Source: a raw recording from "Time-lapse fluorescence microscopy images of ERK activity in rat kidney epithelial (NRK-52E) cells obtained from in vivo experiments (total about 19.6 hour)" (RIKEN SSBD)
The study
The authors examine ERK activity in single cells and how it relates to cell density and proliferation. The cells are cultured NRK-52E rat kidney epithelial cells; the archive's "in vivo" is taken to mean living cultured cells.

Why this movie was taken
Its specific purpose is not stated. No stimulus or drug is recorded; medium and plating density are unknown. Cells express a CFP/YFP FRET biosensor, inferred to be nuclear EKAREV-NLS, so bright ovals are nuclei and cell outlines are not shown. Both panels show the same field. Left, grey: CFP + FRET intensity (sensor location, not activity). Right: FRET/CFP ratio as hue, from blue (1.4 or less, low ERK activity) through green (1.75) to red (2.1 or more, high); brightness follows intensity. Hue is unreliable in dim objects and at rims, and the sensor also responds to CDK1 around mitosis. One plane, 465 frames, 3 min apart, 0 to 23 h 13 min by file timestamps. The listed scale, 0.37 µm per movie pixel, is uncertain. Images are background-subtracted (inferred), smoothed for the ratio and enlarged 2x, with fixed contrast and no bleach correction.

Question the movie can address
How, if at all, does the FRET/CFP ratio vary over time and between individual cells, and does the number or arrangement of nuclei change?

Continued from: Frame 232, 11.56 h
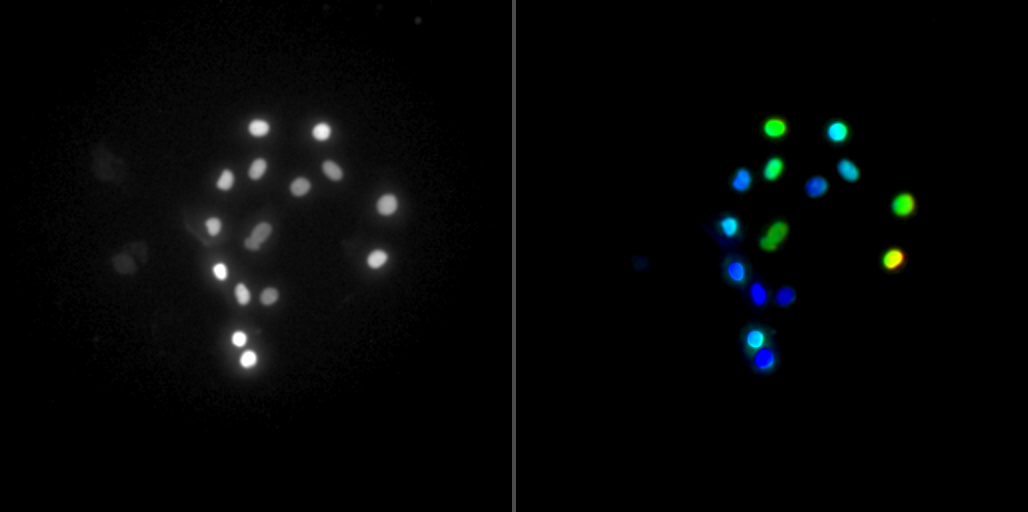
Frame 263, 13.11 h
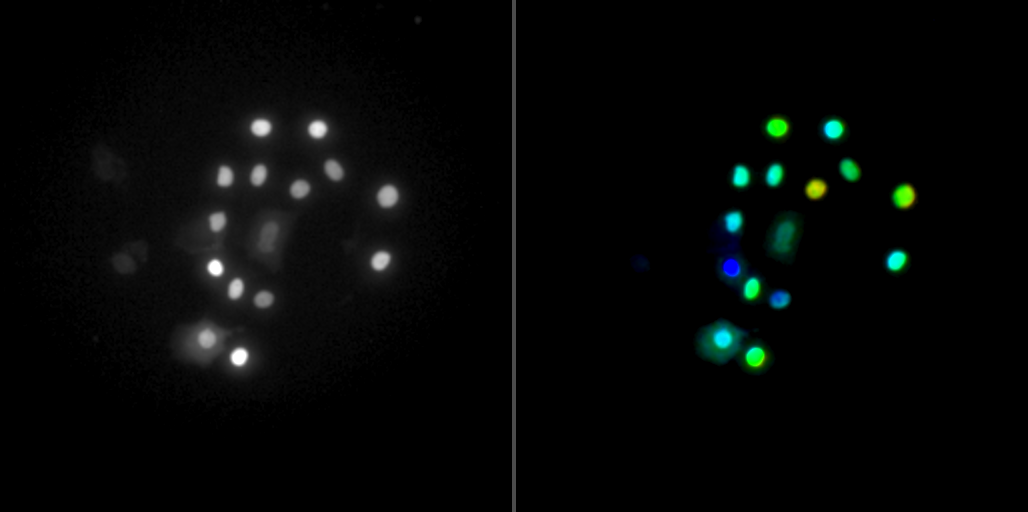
The lower daughter of the fifth division repeatedly loses nuclear containment, little more than an hour after its nucleus formed. It is highly active at 11.81 h, shows a slight bulge, and spills sensor from 11.91 h, again at 12.31 h and more heavily by 12.61 h, around a still visible nucleus. Import has largely refilled it by 12.86 h, but it has leaked again by 13.11 h. This fits rupture and repair better than mitosis, perhaps through an incompletely rebuilt envelope. The cytoplasmic ratio is high at 12.31 h and lower at 13.11 h, so leakage alone does not set the ratio. The dim central cell also leaks at 11.81 and 13.11 h and recovers between, strengthening the earlier rupture reading.

ERK pulses alternate between some neighbours. One upper daughter peaks at 11.81 and 12.81 h, while the upper older daughter beside it peaks at 12.61 and 13.16 h. Lower cells instead converge: the left nucleus of the adjacent pair fires alone at 12.5 h, then four lower cells, including both of that pair, peak together at 12.96 to 13.01 h. That fits shared input or relay. The upper daughter of the fifth division stays low. Fourteen strongly labelled nuclei remain.

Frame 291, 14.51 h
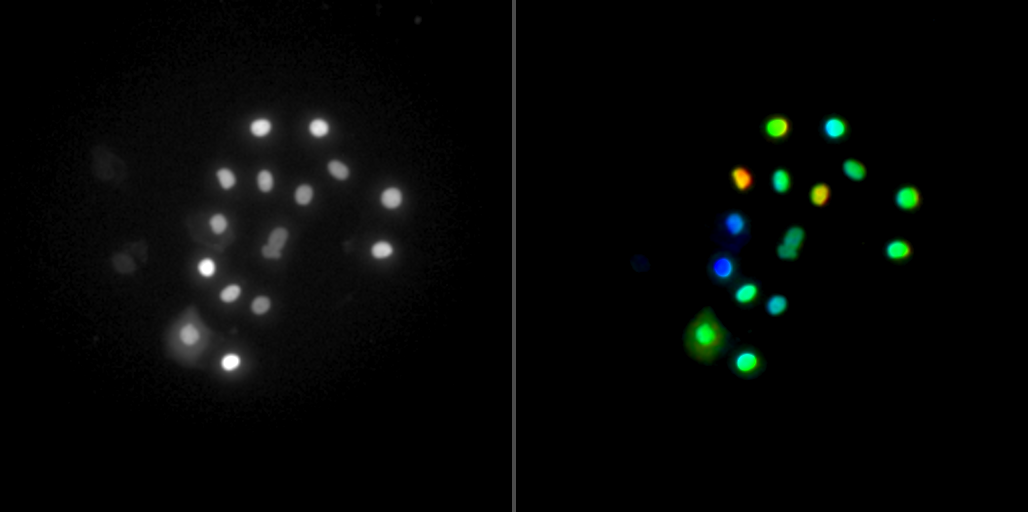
The lower daughter of the fifth division cycles through at least two more rounds of containment and leakage. Its nucleus has refilled by 13.56 h, leaks at 13.81 h, and has refilled by 14.06 h with a bulge on its upper side. The bulge persists until sensor floods the cytoplasm again at 14.51 h, and the nucleus is then round, as if the bulge had burst. In other cells, blebs form first and the same bleb can rupture repeatedly [PMC13761373]. The ratio is low when the nucleus is full at 13.56 h and high when it is full at 14.06 h, so containment alone does not set it. The dim central cell leaks too, near 13.8 and 14.35 h, its nucleus now lobed, and the lower daughter of the fourth division leaks once at 13.41 h with its ratio low throughout.

ERK pulses remain brief. The upper older daughter is very high at 13.81 h, low by 14.06 h and high again by 14.46 h. The upper-right cell peaks at 13.81 h and the upper right-edge cell at 14.0 h. Among the lower cells, four peak between 13.91 and 14.06 h, including the long-silent upper daughter of the fifth division, which fits shared input or relay. Fourteen strongly labelled nuclei remain.

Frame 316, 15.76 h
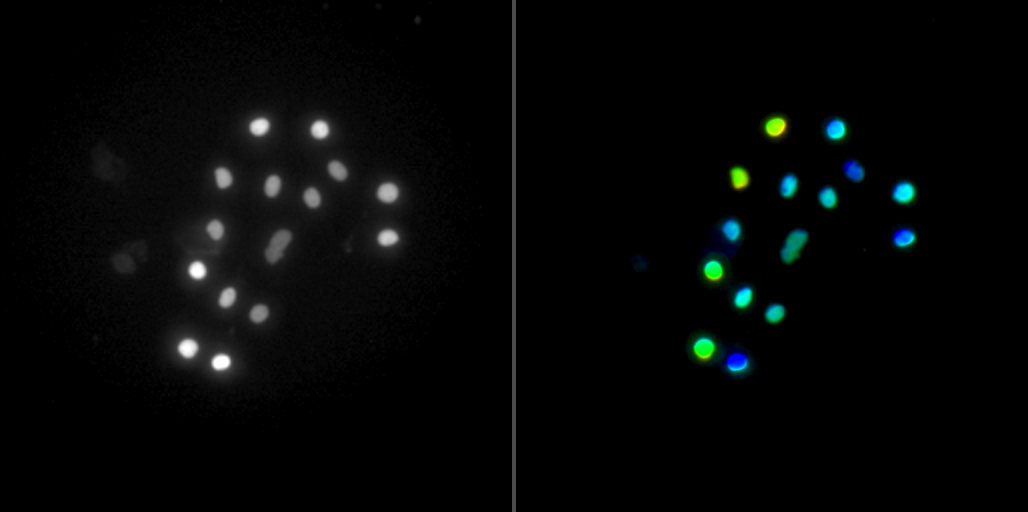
The repeatedly leaking lower-left daughter swings between high and low ERK activity while its nuclear barrier is open, so leakage does not abolish signalling. Its sensor is still spread through the cytoplasm as the ratio falls by 14.71 h, recovers at 14.91 to 15.11 h, when it leaks afresh, and falls again by 15.36 h, in nucleus and cytoplasm together. Import has refilled the nucleus by 15.56 h with the ratio still low, and activity rises only by 15.76 h, so any link between resealing and ERK activation is neither immediate nor fixed. The dim central cell leaks and recovers too, at about 14.6 and 15.3 h.

The small bright nucleus surges at 15.11 h within a wider event: six lower cells peak between 15.0 and 15.3 h. From 12 h to now these lower cells coincide more than chance would give, which favours shared input or relay. The distant upper-right cell also peaks at 15.11 h, so synchrony need not mean contact. The leftmost upper cell instead stays fairly high, with rapid ripples, while the upper right-edge cell has fallen low and stopped pulsing since about 15.1 h. Fourteen strongly labelled nuclei remain, without division.

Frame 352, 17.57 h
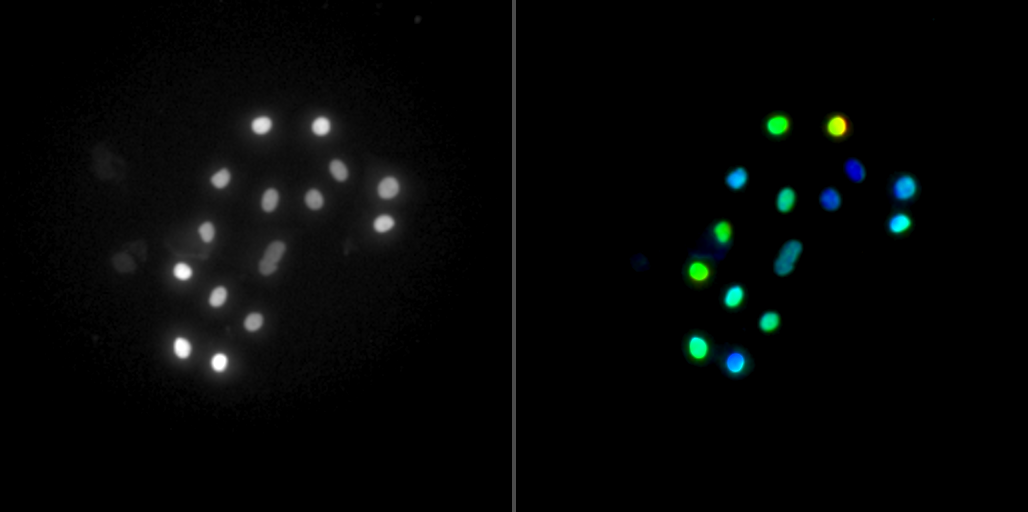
The upper-right cell switches from weak activity to very strong firing: quiet until about 16.3 h, it pulses at 16.66 h, then climbs from 17.0 h to the top of the scale and holds there until 17.45 h. The upper-left and leftmost cells pulse together at 15.86 h and again near 16.5 h, and the upper-left cell fires once more at 17.0 h. Because these two coincide, and the upper-right cell had already fired at 16.66 h, no single wave passes along the row. The leftmost cell is low by 17.57 h, so its earlier steady level was temporary, and strong firing probably recruited negative feedback.

Lower down, the small bright nucleus and both bottom nuclei drop together at 16.36 h, then recover at different times, suggesting that shared input is overlaid by cell-specific feedback. The upper right-edge cell stays silent throughout, its ratio flat and low, while its lower neighbour makes one moderate pulse at 17.1 h.

The dim central cell spills sensor near 15.91, 16.66 and 17.0 h and refills each time without a high ratio, again favouring rupture and repair. The right-edge nuclei draw closer, probably by migration. Fourteen strongly labelled nuclei remain, without division.

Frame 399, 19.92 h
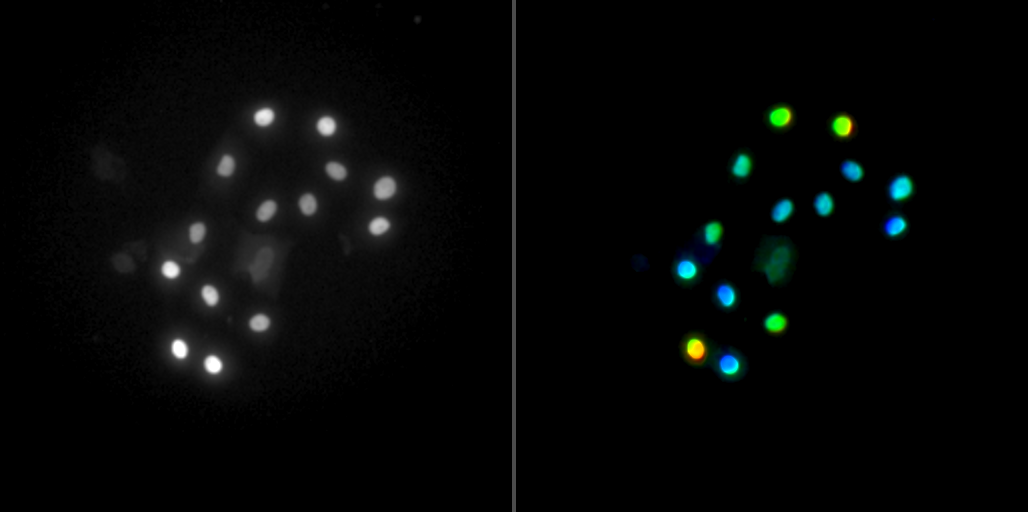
The two uppermost cells fire far more strongly than most cells beneath them, suggesting local differences in ERK input or feedback. The upper-right cell reaches the top of the scale at 17.87 h, dips near 18.05 h, is back by 18.4 h and stays high until 19.2 h, then drops to a low-intermediate level near 19.45 h before surging again by 19.65 h. The upper-left cell pulses at 17.97, 18.52 and 19.12 h. Neither divides, so these fit ERK activity better than CDK1. The upper right-edge cell stays silent despite these active neighbours.

Elsewhere, neighbours disagree. The bottom nuclei tend to alternate, the right higher at 17.97 and 19.12 h, the left very high by 19.92 h as its partner falls. In the adjacent pair, the right nucleus pulses at 18.72 h while the left stays low, weakening the earlier case for shared signalling.

The leftmost upper cell grows a nuclear bulge from about 19.0 h and spills its sensor at 19.32 h. Its ratio then falls, rebounds strongly at 19.72 h and has eased by 19.92 h as the nucleus refills, fitting rupture and repair. The dim central cell leaks near 18.2, 18.65, 19.5 and 19.9 h, refilling between. Fourteen strongly labelled nuclei remain, without division.

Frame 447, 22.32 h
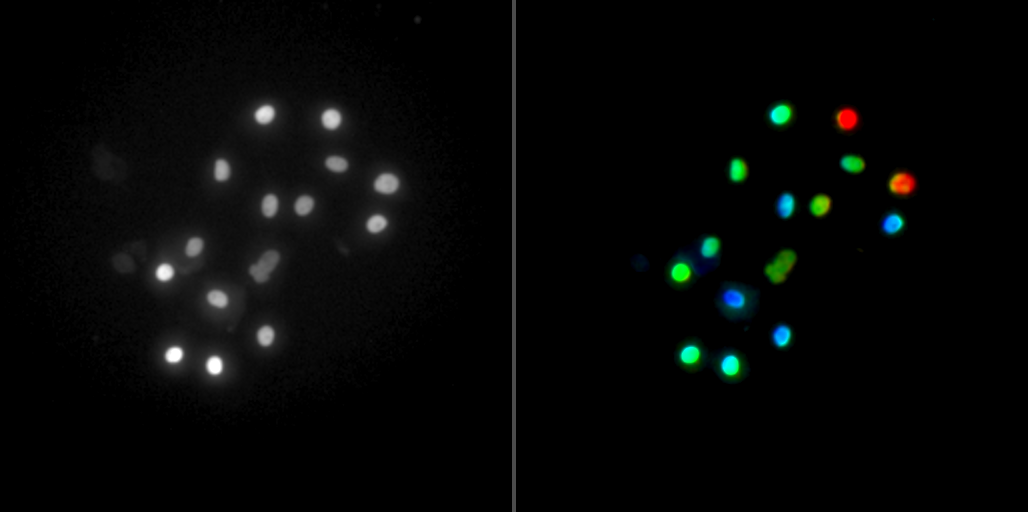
The upper right-edge cell ends about five hours of silence: it rises modestly at 20.1 h, is very high by 20.65 h and stays mostly near the top of the scale, with dips near 21.2 and 21.9 h. Its input or feedback has evidently reset, since neither division nor leakage accompanies the change. At 20.72 h the top-left and top-right cells and a lower-left daughter are also very high, yet the cell beneath the top-right one is near the bottom of the scale and rises only weakly at 20.95 h. A signal released by the active cells would have to be poorly received there, perhaps through fewer receptors or stronger feedback, or the others simply coincide. The lower right-edge cell rises at 21.1 and 21.8 h, when its neighbour dips, but this could be chance.

The dim central cell leaks near 20.3 h, refills by 20.72 h and leaks again near 21.6 h, its nucleus lobed. The cell below it bulges slightly at 21.97 h and spills sensor at 22.02 h around a visible nucleus; its ratio falls to the bottom of the scale, favouring rupture over mitosis, and by 22.32 h it is still refilling. Fourteen strongly labelled nuclei remain, without division.

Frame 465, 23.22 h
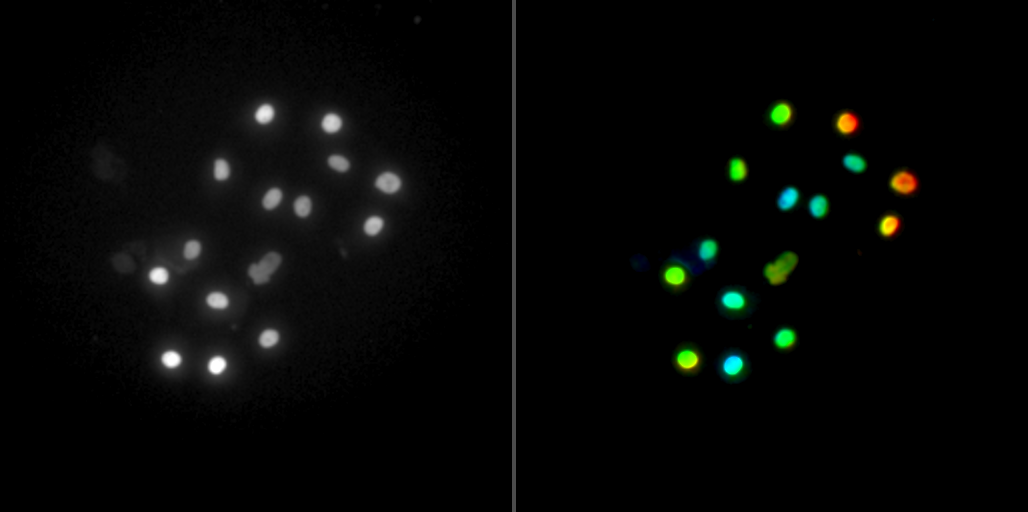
ERK activity stays pulsatile to the end, and long and brief firing occur side by side. The top-right cell remains high throughout, while the top-left cell fires strongly near 22.62 h and more weakly at 23.1 h. The cell beneath the top-right one pulses at 22.37 h, drops to a low level by 22.77 h despite active neighbours, and pulses again at 23.0 h, so it keeps its own rhythm. The lower right-edge cell is low at 22.92 h, then surges by 23.17 h. The bottom nuclei again alternate, the left recovering as the right falls.

The cell below the dim central one has largely refilled by 22.47 h without dividing, supporting rupture and repair, and its ratio rises. The upper right-edge cell leaks faintly at 22.92 h as its ratio dips, then recovers.

Fourteen strongly labelled nuclei remain. Strong ERK pulses have continued for over 12 hours without a division, so pulsing alone evidently does not trigger prompt mitosis; limiting growth factors or cell-cycle timing could explain the pause.

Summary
Growth-factor receptors can drive Ras, Raf, MEK and ERK, while phosphatases reverse ERK's work, so the nuclear sensor reports a balance. In these cells that balance tips back and forth throughout the movie. Most pulses last about 15 minutes at half height, a few approach an hour, and most cells fire at roughly 10 to 30 strong pulses per day, similar to the 8 to 20 reported for this cell line [PMC6387119]. Cells also change mode: the upper-right cell stays mostly near the top of the scale after 17 h, and the upper right-edge cell is silent from about 15 to 20 h, then fires strongly.

Five cells divide: one by 1.00 h, two near 2.6 h, one near 7.1 h and one by 10.7 h. As each envelope breaks down, sensor fills the cell at a high ratio, probably through CDK1. At mitotic exit the ratio collapses, fitting phosphatase action, then new nuclei import sensor and ERK activity returns at different times, even between sisters.

After 10.7 h no labelled cell divides, yet pulsing continues strongly to 23.22 h. Several interphase cells meanwhile spill sensor and refill around a persistent nucleus, probably through envelope rupture and repair. Nuclei also move, probably by migration: from 12 h to the end their typical spacing grows by about a fifth, so the group loosens.

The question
The movie answers this partly. ERK activity clearly varies between cells and over time: at 0.00 h nuclei already differ, and at 14.51 and 23.22 h low cells lie near highly active ones. The upper-left cell surges at 2.65 h without dividing, so ERK pulsing is likely, whereas ratios around mitosis probably reflect CDK1. Neighbours sometimes fire together: ten of twelve bright nuclei peak near 3.25 h, and the six lower cells coincide more than chance from 12 to 15.6 h, but not afterwards. Strongly labelled nuclei rise from eight to twelve by about 2.65 h, thirteen by 9.36 h and fourteen by 10.7 h, then hold, with modest rearrangement. Whether shared firing is relay or common input, any density effect and a causal link to proliferation remain unresolved. There is one small group, no perturbation, a scale that saturates, possibly unlabelled cells and no bleach correction. The companion recording shows part of this same group, so it is not a replicate.

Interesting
1. Several nuclei lose and regain sensor without dividing, especially the upper right-edge, lower-left (14.51 h) and dim central cells. In four cells a nuclear bulge preceded at least one leak and vanished with it, as expected if blebs burst [PMC13761373]. In 13 of 15 leaks measured in bright cells the ratio fell within 15 minutes, by 0.1 on average, and it typically rebounded within half an hour. This could mean weak lamina, confinement or light damage, and altered access to phosphatases. Leakage is certain; rupture is likely. Test it with lamin and cGAS or BAF markers, and with reduced illumination.

2. Sensor phosphorylation collapses at mitotic exit (2.65 h), and sisters often recover at different times. Phosphatases may reset the pathway, with each daughter restarting separately. The collapse is certain, its cause moderately so. Test it with CDK1, MEK and phosphatase inhibitors and a non-phosphorylatable sensor.

3. Divisions stop after 10.7 h while strong pulses persist, so pulsing alone does not prompt mitosis. Cell-cycle timing, depleted factors or phototoxicity could explain this. The pause is clear here, but with few cells its meaning is uncertain. Test it with a FUCCI reporter, fresh medium, lower light and optogenetic ERK pulses.

